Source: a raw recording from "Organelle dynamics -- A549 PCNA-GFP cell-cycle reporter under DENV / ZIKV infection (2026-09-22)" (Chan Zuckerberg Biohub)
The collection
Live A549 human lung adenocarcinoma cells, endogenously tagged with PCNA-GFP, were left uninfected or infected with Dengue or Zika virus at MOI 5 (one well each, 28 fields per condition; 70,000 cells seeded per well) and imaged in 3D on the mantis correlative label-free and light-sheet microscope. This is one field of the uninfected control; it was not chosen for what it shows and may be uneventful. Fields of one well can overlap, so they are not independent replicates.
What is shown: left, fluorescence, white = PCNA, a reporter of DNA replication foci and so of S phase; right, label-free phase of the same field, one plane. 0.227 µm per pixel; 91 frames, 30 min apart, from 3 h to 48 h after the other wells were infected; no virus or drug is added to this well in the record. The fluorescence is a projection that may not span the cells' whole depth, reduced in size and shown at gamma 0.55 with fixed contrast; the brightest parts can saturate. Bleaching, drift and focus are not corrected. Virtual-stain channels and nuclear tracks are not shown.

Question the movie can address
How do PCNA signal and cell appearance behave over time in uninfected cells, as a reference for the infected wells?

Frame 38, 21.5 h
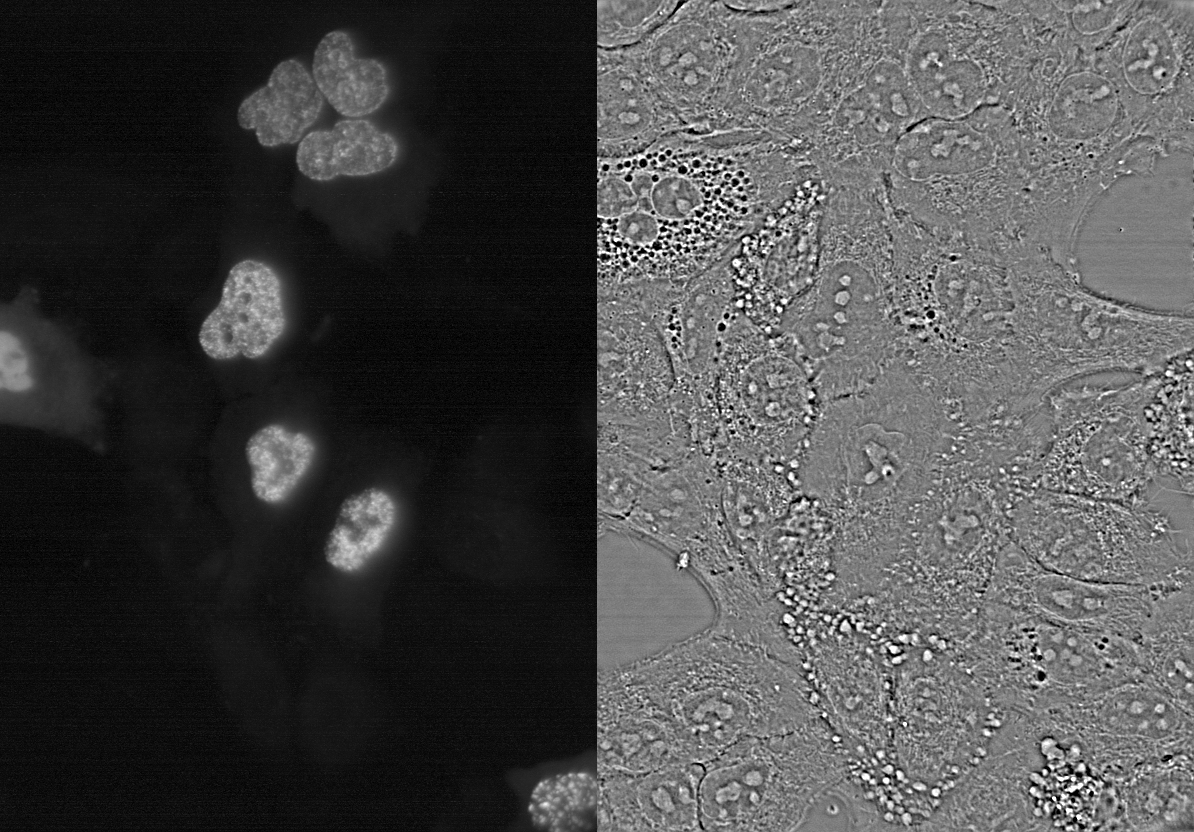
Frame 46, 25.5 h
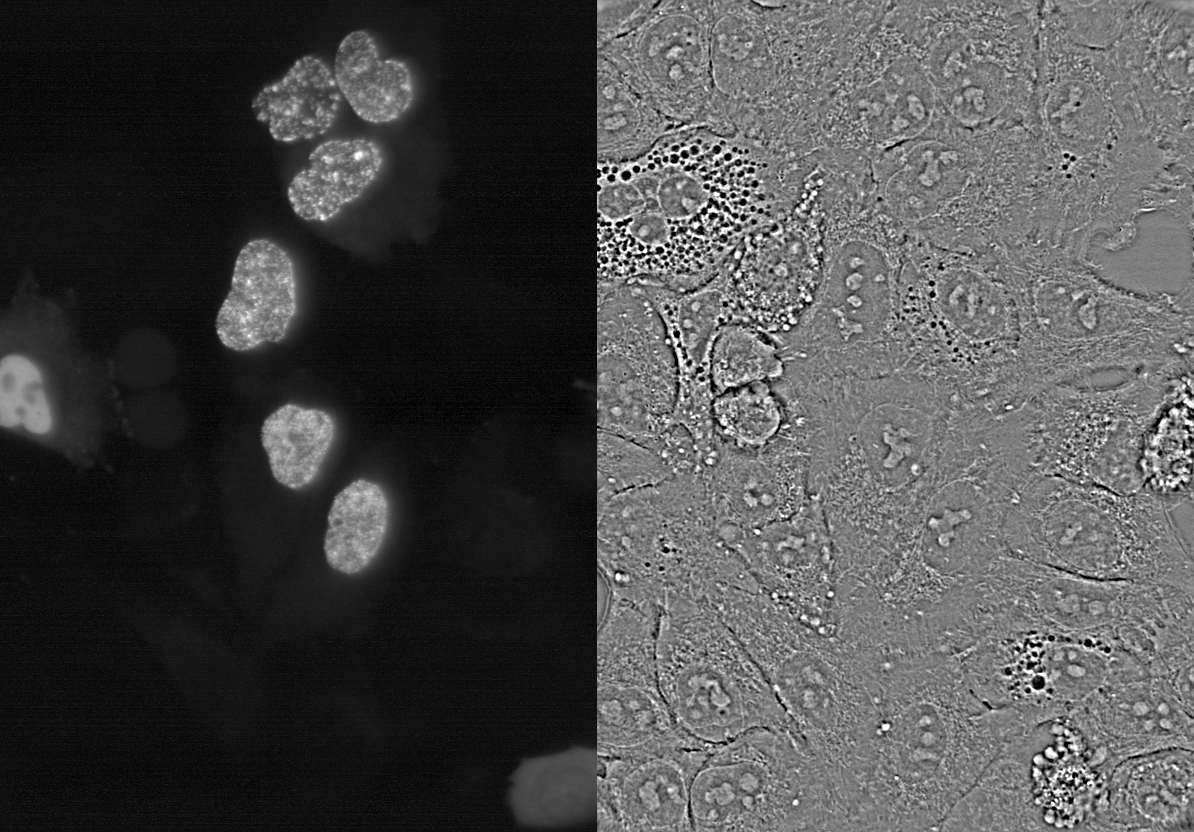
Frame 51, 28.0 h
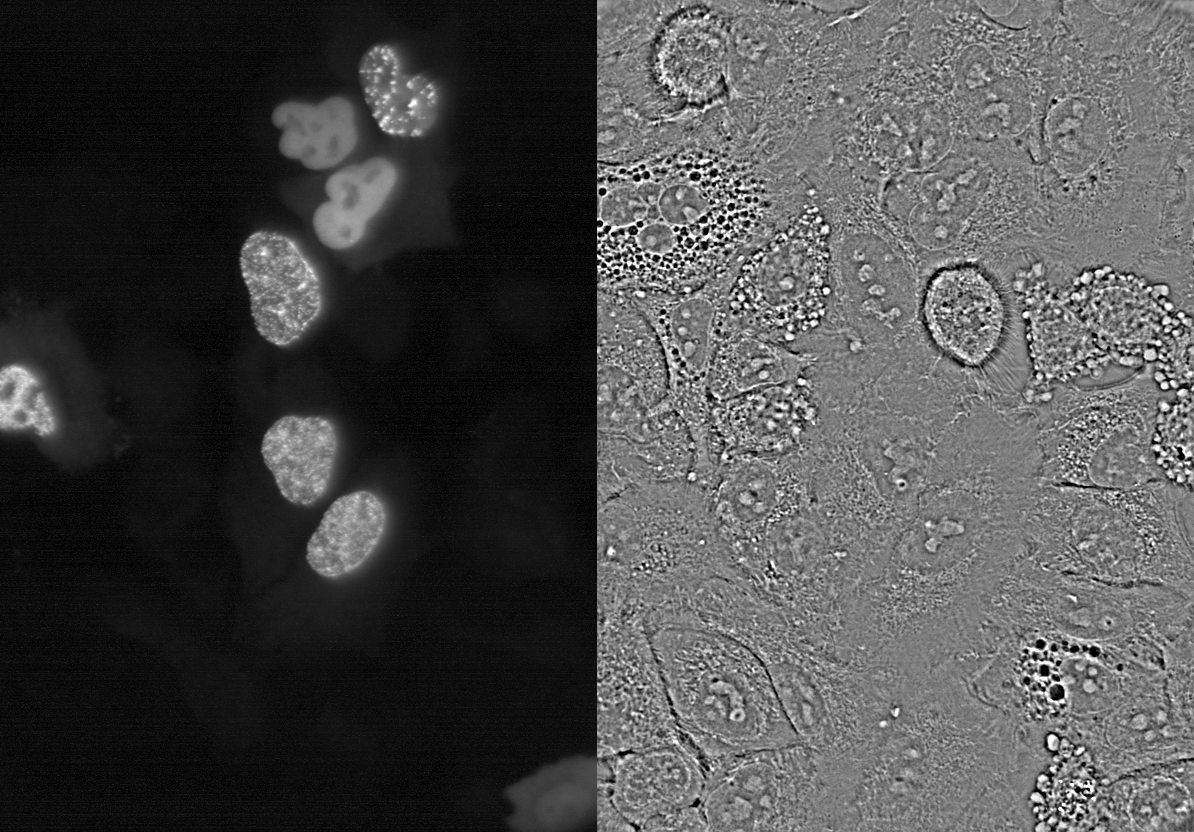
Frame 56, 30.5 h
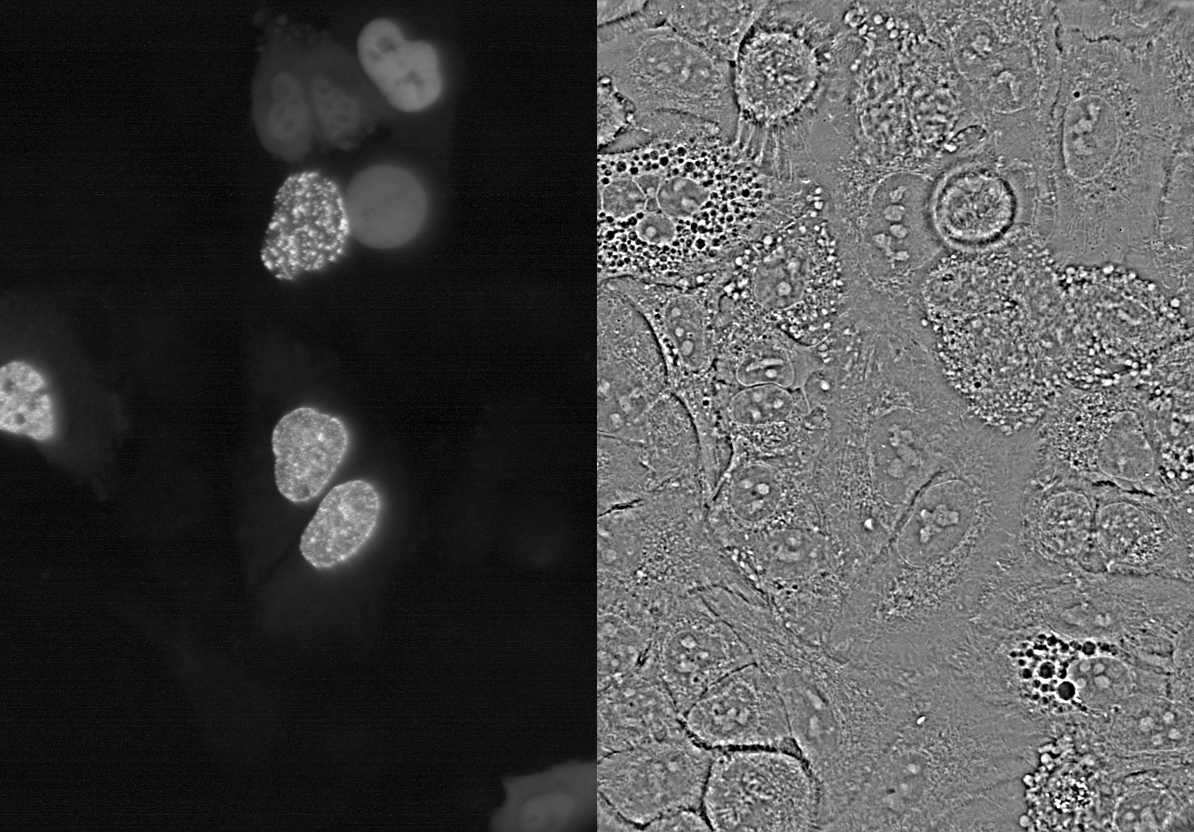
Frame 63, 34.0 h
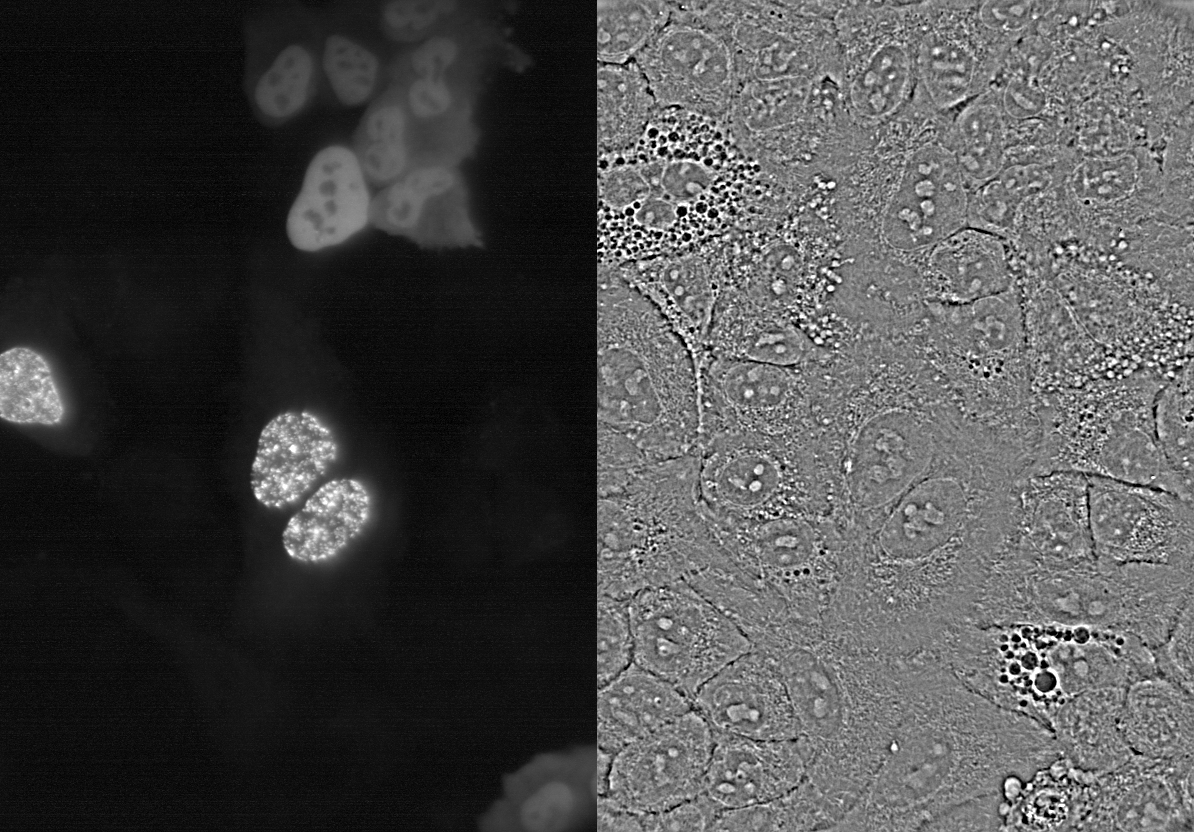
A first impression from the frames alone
Persistent cytoplasmic PCNA after mitosis may predict a long G1. Frames: daughters that cleared PCNA into the nucleus quickly often entered S early (newest pair G1 about 6.5-7 h; a daughter of the lower sister about 7.5 h). Cells with lasting cytoplasmic PCNA were later: left-edge cell about 9-10 h, trio's lower-cell daughters focus-free at about 17 h, lower-right cell focus-free at about 23 h, upper sister's daughters not yet in S at 48 h. Inference: nuclear PCNA recovery in the first hours may report a commitment decision made at mitotic exit. In other cell types, CDK2 activity at that time is known to separate proliferating from pausing daughters. Two counterexamples limit this: the later-starting daughter imported promptly yet had a G1 of about 10 h, and its own daughters look fairly well cleared but are still in G1 about 11.5 h after birth.

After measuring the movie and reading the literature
PCNA nuclear return does not predict sister order
Across 39 daughter cells, those that kept more of the replication protein PCNA outside the nucleus tended weakly to copy their DNA later, but the cell of a sister pair that refilled its nucleus better started first in only 5 of 12 pairs, so a decision made by each daughter is not supported.

What cannot be tested here comes first: these are 2D projections of one PCNA channel, with no CDK2, p21 or independent import reporter and no thickness correction. Any commitment mechanism is inference.

When an A549 cell divides, PCNA spreads through the whole cell and then returns to the nucleus during G1. The first reader noticed that daughters with a bright cytoplasm seemed to start DNA replication later, and proposed that early nuclear return reports a decision made at mitotic exit.

I timed births and first replication foci by eye and measured the nuclear-to-cytoplasmic ratio about 3 h after birth in 39 daughters of 20 families in five uninfected fields. In this movie the described timings mostly hold: the corner cell (ratio 1.2) had no foci for at least 23 h and the lower upper-cluster pair (about 2.1) for at least 17 h, while the third founder's daughters (8-10) entered S at 6.5-7.5 h. The left-edge cell was misdescribed: it cleared promptly (5.1) yet took 9.5 h.

The decisive contrast is between sisters, which share mother, birth time and surroundings. The better importer started first in 5 of 12 informative pairs, 1 of 5 in the main movie, and 4 of 8 where ratios differed by at least 1.25-fold. These are few and many differences are small, so a weak effect could be missed. Sisters instead resemble each other in ratio (0.89, 17 pairs) and in G1 length (0.76, 10 pairs).

Between families a weak trend exists and speaks partly against a null reading. Concordance is 0.66 over all cells (interval 0.50-0.79), 0.69 in early-born cells, and family rank correlation is -0.56. It is 0.73 in the main movie, but 0.63 without three cells and 0.47 (0.26-0.69) in the other four fields, which include N/C near 1 with G1 of 11-11.5 h and about 2.5 with 37.5 h or more. The automatic method gave 0.57-0.60 overall and 0.46 elsewhere. Mother and daughter ratios correlate (0.54), but mother ratio against G1 is not significant (p=0.08).

Projection could produce part of this: overlapping and rounded cells raise the apparent cytoplasm, and sisters share that geometry. It cannot account for the eye-read onset times.

My reading is that early PCNA partition is mainly a family property and that a few slow families suggest the rule. Sister-correlated G1 with inherited p21 is published (PMC5364389), as is nuclear PCNA behaviour after mitosis (PMC5464964), the nearest paper opened. What remains is sister similarity in PCNA partition in A549, a new case of a known kind. An inherited state linking partition and G1 stays open; the 28 tracked 3D fields could test it.

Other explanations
(1) Nuclear PCNA recovery reports a commitment decision at mitotic exit. For: the longest G1s in the main movie have the lowest N/C (corner cell and the >=17 h pair). Against: 5 of 12 sister pairs; N/C near 1 with G1 of 11 h; N/C about 2.5 with G1 of 37.5 h or more. A decision common to both sisters is not tested by sister contrasts. About 10%.
(2) Inherited maternal state sets both G1 length and PCNA partition. For: mother N/C ranks family G1 as well as daughter N/C (0.66 each); maternal p21 inheritance is published (PMC5364389). Against: both intervals include 0.5, mother-G1 p=0.08, same family contradictions, nothing measured links p21 to PCNA partition. About 15%.
(3) Thickness, overlap or projection drives the ratio. For: crowded upper-cluster cells overlap, rounded bright cells in field 0046 give N/C near 1. Against: a spread, well-separated daughter in field 0140 also has high cytoplasm with a clear nucleus. As main cause about 15%; as a contributor likely.
(4) Crowding or time. For: many late-born families are censored and long. Against: birth time alone gives 0.57; N/C unrelated to birth frame (rho 0.15, p=0.36). About 5%.

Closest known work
Nearest opened: PMC5464964 (passages read): endogenous mRuby-PCNA; moves to cytoplasm at nuclear envelope breakdown; nuclear PCNA low for 8-10 h after mitosis, then rises; lost in quiescence; asks whether cyclin D1 in the mother or in the first 4 h of daughters predicts G1 (weakly; initial levels highly sister-correlated). Same: reporter and design of question. Differs: RPE-1, cyclin D1 rather than PCNA partition; no PCNA N/C versus G1 in the passages read.
PMC5364389 (passages read): maternal p21 inherited; sisters correlate in p21 (R=0.81) and G1 length (R=0.53); p21 with G1 length R=0.62. Same: family-level G1 control. Differs: PCNA used only for staging.
PMC5608403 (opened, no match for PCNA or A549). PMC2882901 (not opened): tightly bound PCNA and Mcm6 define two G1 states in extracted cells. PMC6039982 (not opened): A549 pedigree correlations under toxin.
Left as new: only that sisters share their early PCNA N/C (17 pairs) in A549; a predictive link to G1 is not established.

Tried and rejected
Global segmentation split S-phase nuclei and cut bright cytoplasm (a check gave no output). Automatic ring N/C mis-masked about 10 cells (for example Db2 scored 6.6 because the whole cell was taken as nucleus); kept as a second method only. The two methods disagree on the order in some sister pairs (for example the upper founder's pair), showing how small many sister differences are. Cytoplasmic intensity alone: concordance 0.66 overall, 0.53 in other fields, 0.74 in late-born cells; nuclear intensity alone 0.51. Birth time: 0.57. An ambiguous family in 0140 and saturated cells in 0046 were left out. Mother N/C above about 20 is limited by halo and background and used as ranks. Points were placed by one reader, not formally blind. Regression on 3D stacks in all 28 fields, CDK2/p21 and NLS reporter tests could not be run.

